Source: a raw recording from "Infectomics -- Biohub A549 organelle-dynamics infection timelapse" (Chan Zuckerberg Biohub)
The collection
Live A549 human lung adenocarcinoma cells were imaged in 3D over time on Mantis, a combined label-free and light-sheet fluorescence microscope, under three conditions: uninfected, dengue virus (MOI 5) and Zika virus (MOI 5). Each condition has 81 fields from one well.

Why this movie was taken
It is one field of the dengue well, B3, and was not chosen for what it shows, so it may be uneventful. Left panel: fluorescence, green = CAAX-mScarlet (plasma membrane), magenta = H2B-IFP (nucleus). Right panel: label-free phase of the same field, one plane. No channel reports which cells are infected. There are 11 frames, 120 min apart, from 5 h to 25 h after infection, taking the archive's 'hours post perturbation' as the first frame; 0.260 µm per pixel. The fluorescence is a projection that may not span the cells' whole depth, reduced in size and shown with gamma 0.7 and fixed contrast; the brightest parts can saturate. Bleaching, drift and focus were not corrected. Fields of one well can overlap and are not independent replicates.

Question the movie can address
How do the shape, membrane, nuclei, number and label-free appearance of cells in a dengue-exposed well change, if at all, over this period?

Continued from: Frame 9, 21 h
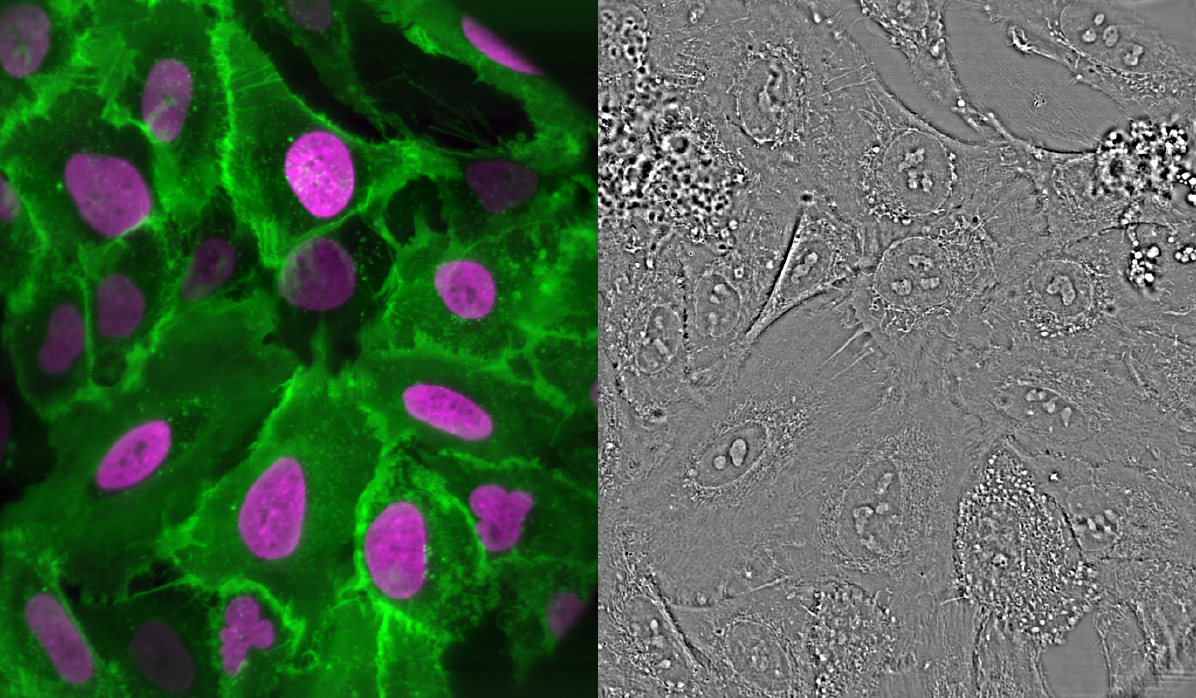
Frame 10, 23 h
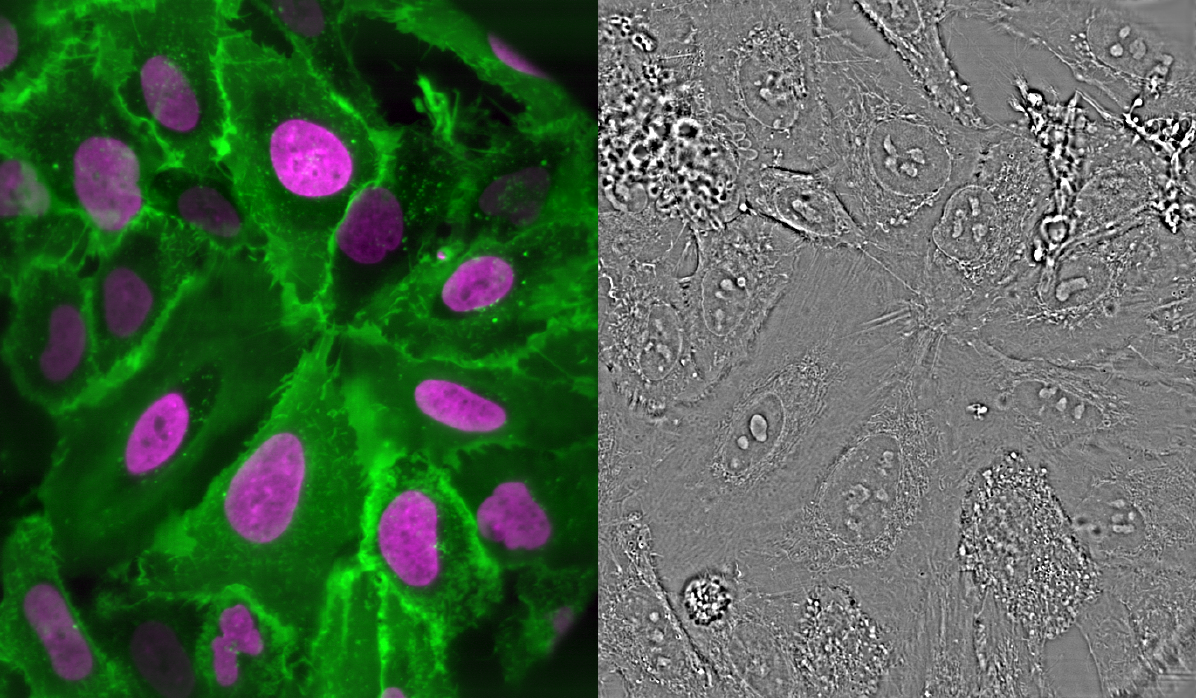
The sheet closes one space while evidence of death appears beside another. The low-CAAX cell has slid up along the right flank of the brightest-nucleus cell, which sends a narrow lamella down beside it. Their neighbours have converged on the vacated area, meeting at a point from which fine fibres radiate in phase, probably adhesion or retraction fibres.

The right-hand refractile clumps have spread into strands, with tangled CAAX-rich membrane at the remaining gap. A small H2B-positive body lies near the strands' lower end, so at least some of this debris probably comes from a dead cell. The dim nucleus beneath remains uncondensed, favouring a living cell under debris. At upper left, a nucleus has likewise come further into view beneath the refractile mass. At lower left a compact ball of refractile bodies, about 13 µm across, has appeared beside flat, intact cells. It resembles a shrunken dead cell or cluster of cell fragments, but no H2B lies in it within the projected depth.

The three-lobed daughter nucleus has enlarged and partly smoothed, weakening my segregation-error suggestion and favouring slow post-mitotic reshaping. The lower-left nucleus stays lobed, and the granular lower-central cell persists, its nucleus now indented. Dengue involvement cannot be assigned.

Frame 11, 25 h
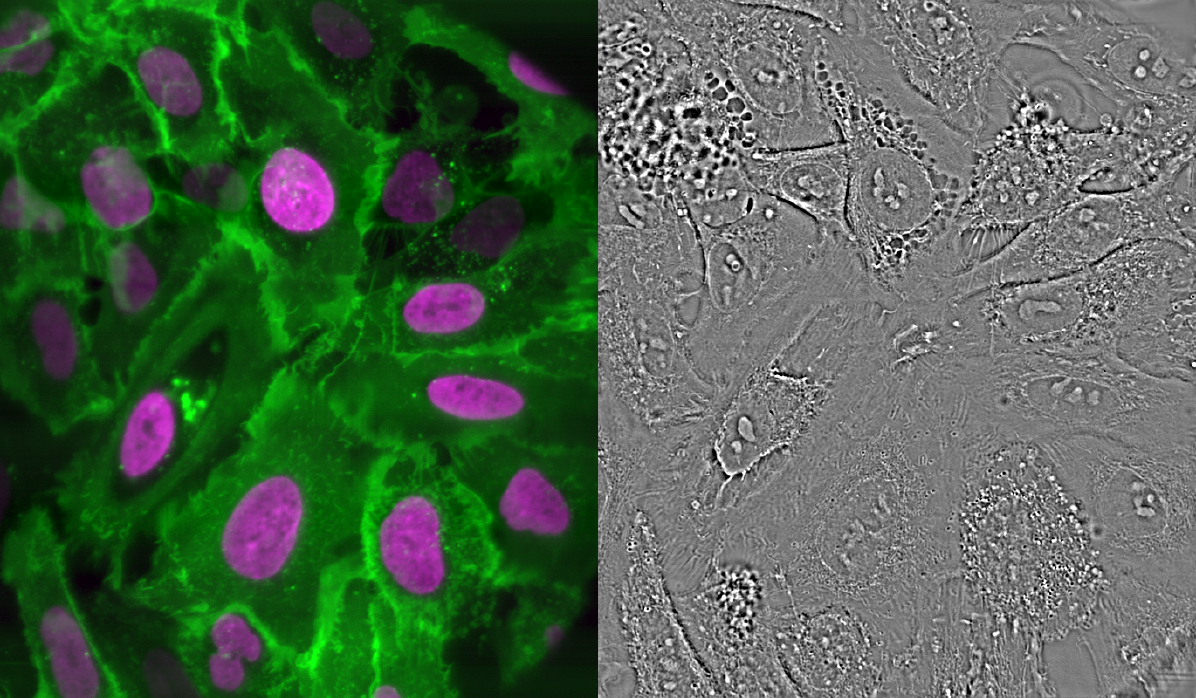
The sheet remains mostly alive and motile, but two cells have changed abruptly. The brightest-nucleus cell, whose cytoplasm was fine-textured at 23 h, is now packed with phase-dark, thin-walled bodies a few micrometres wide, crowded around its nucleus. They are probably vacuoles, though adhering material is not excluded; its nucleus stays smooth, with nucleoli. Zika virus can swell ER into such vacuoles (PMC6971992), and dengue exposure vacuolates blood monocytic phagocytes (PMC8121593), but other stresses do so too.

The flat cell left of centre has gained a sharp phase edge around its central body, with large CAAX-rich clumps beside the nucleus, while thin CAAX-positive cytoplasm still extends around it. This is probably partial contraction with membrane internalisation or blebbing. Its nucleus is unchanged in size, about 24 by 13 µm, and keeps its nucleoli, so death is unproven.

The low-CAAX cell has moved up and away from the former meeting point, leaving retraction fibres. Most right-hand strands and the small H2B body are gone; the dim nucleus beneath shows nucleoli, supporting a living cell. The lower-left refractile ball has loosened. The three-lobed daughter nucleus is smoother still. By 25 h this field shows local stress, probable vacuolation and debris, without widespread cell loss.

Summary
A549 cells form a loose sheet in which each cell balances adhesion, protrusion and retraction. CAAX reports their borders and fibres, and H2B reports nuclear shape and division. At 5 h the cells were flat, spread and apparently in interphase. From 7 to 15 h they repeatedly exchanged neighbours, opening and closing gaps spanned by membrane fibres. Probable divisions fell between frames: at the right by 9 h, on the left by 17 h, and lower central-right by 19 h, where a compact nucleus was replaced by two. A small cell that had rounded at 15 h spread again by 17 h, so rounding alone did not mean death. At 17 h a long-granular cell's nucleus was lost from the upper left as refractile debris appeared. Debris also reached the right edge at 21–23 h and the lower left at 23 h, probably including remains of at least one dead cell, while intact nuclei lay beneath. One lower-central cell became strongly granular by 19 h and stayed so. At 25 h the brightest-nucleus cell was packed with probable vacuoles and another had partly contracted around an uncondensed nucleus, while most neighbours remained spread.

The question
The movie answers this partly. Cell shape and neighbours changed throughout, and probable divisions (9, 17 and 19 h) show that exposure did not stop proliferation. The field kept roughly twenty nuclei, but migration across its edges prevents a true count of growth or death. Most nuclei stayed smooth, with visible nucleoli.

Label-free texture changed most. Coarse, high-contrast phase structure rose from about 2.5% of the field at 5 h to 10% at 25 h. Two other dengue fields reached 12% and, in a sparse field, 3.5%; three uninfected fields ended at 1.2%, 1.5% and 5.2%. Dark-bodied, vacuole-like cytoplasm was seen at 25 h in all three dengue fields and in none of the uninfected ones. Dying-looking cells and lobed nuclei occurred in uninfected fields too, so those are not dengue signs. This suggests an effect of exposure on cytoplasmic texture, but with one well per condition, overlapping fields and no infection marker it does not establish one. In other work, A549 cells given dengue at the same MOI were all infected at 28 h without obvious change in shape (PMC3966871).

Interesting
First, the brightest-nucleus cell acquired thin-walled dark bodies between 23 and 25 h while its nucleus stayed intact. I am fairly sure they are vacuoles, but not of their origin. ER, lysosome and lipid labels with dengue NS3 or double-stranded RNA staining would test it.

Second, the lower-central cell filled with phase-dense granules by 19 h yet kept its nucleus and attachment. I am sure of the granularity but not its cause; the same dyes would help.

Third, the contracted cell at 25 h has large CAAX clumps beside its nucleus. They may be internalised membrane, blebs or engulfed material; I am moderately sure they belong to this cell. Faster three-dimensional imaging with endosome and caspase reporters could separate these.

Fourth, two lobed nuclei took different courses: the central-right daughter smoothed from 19 to 25 h, while the lower-left one stayed lobed. Reshaping after mitosis probably explains the first; abnormal division may explain the second. Confidence is fair for the first and low for the second. Imaging mitosis every few minutes with lamin and DNA-content labels would test this.

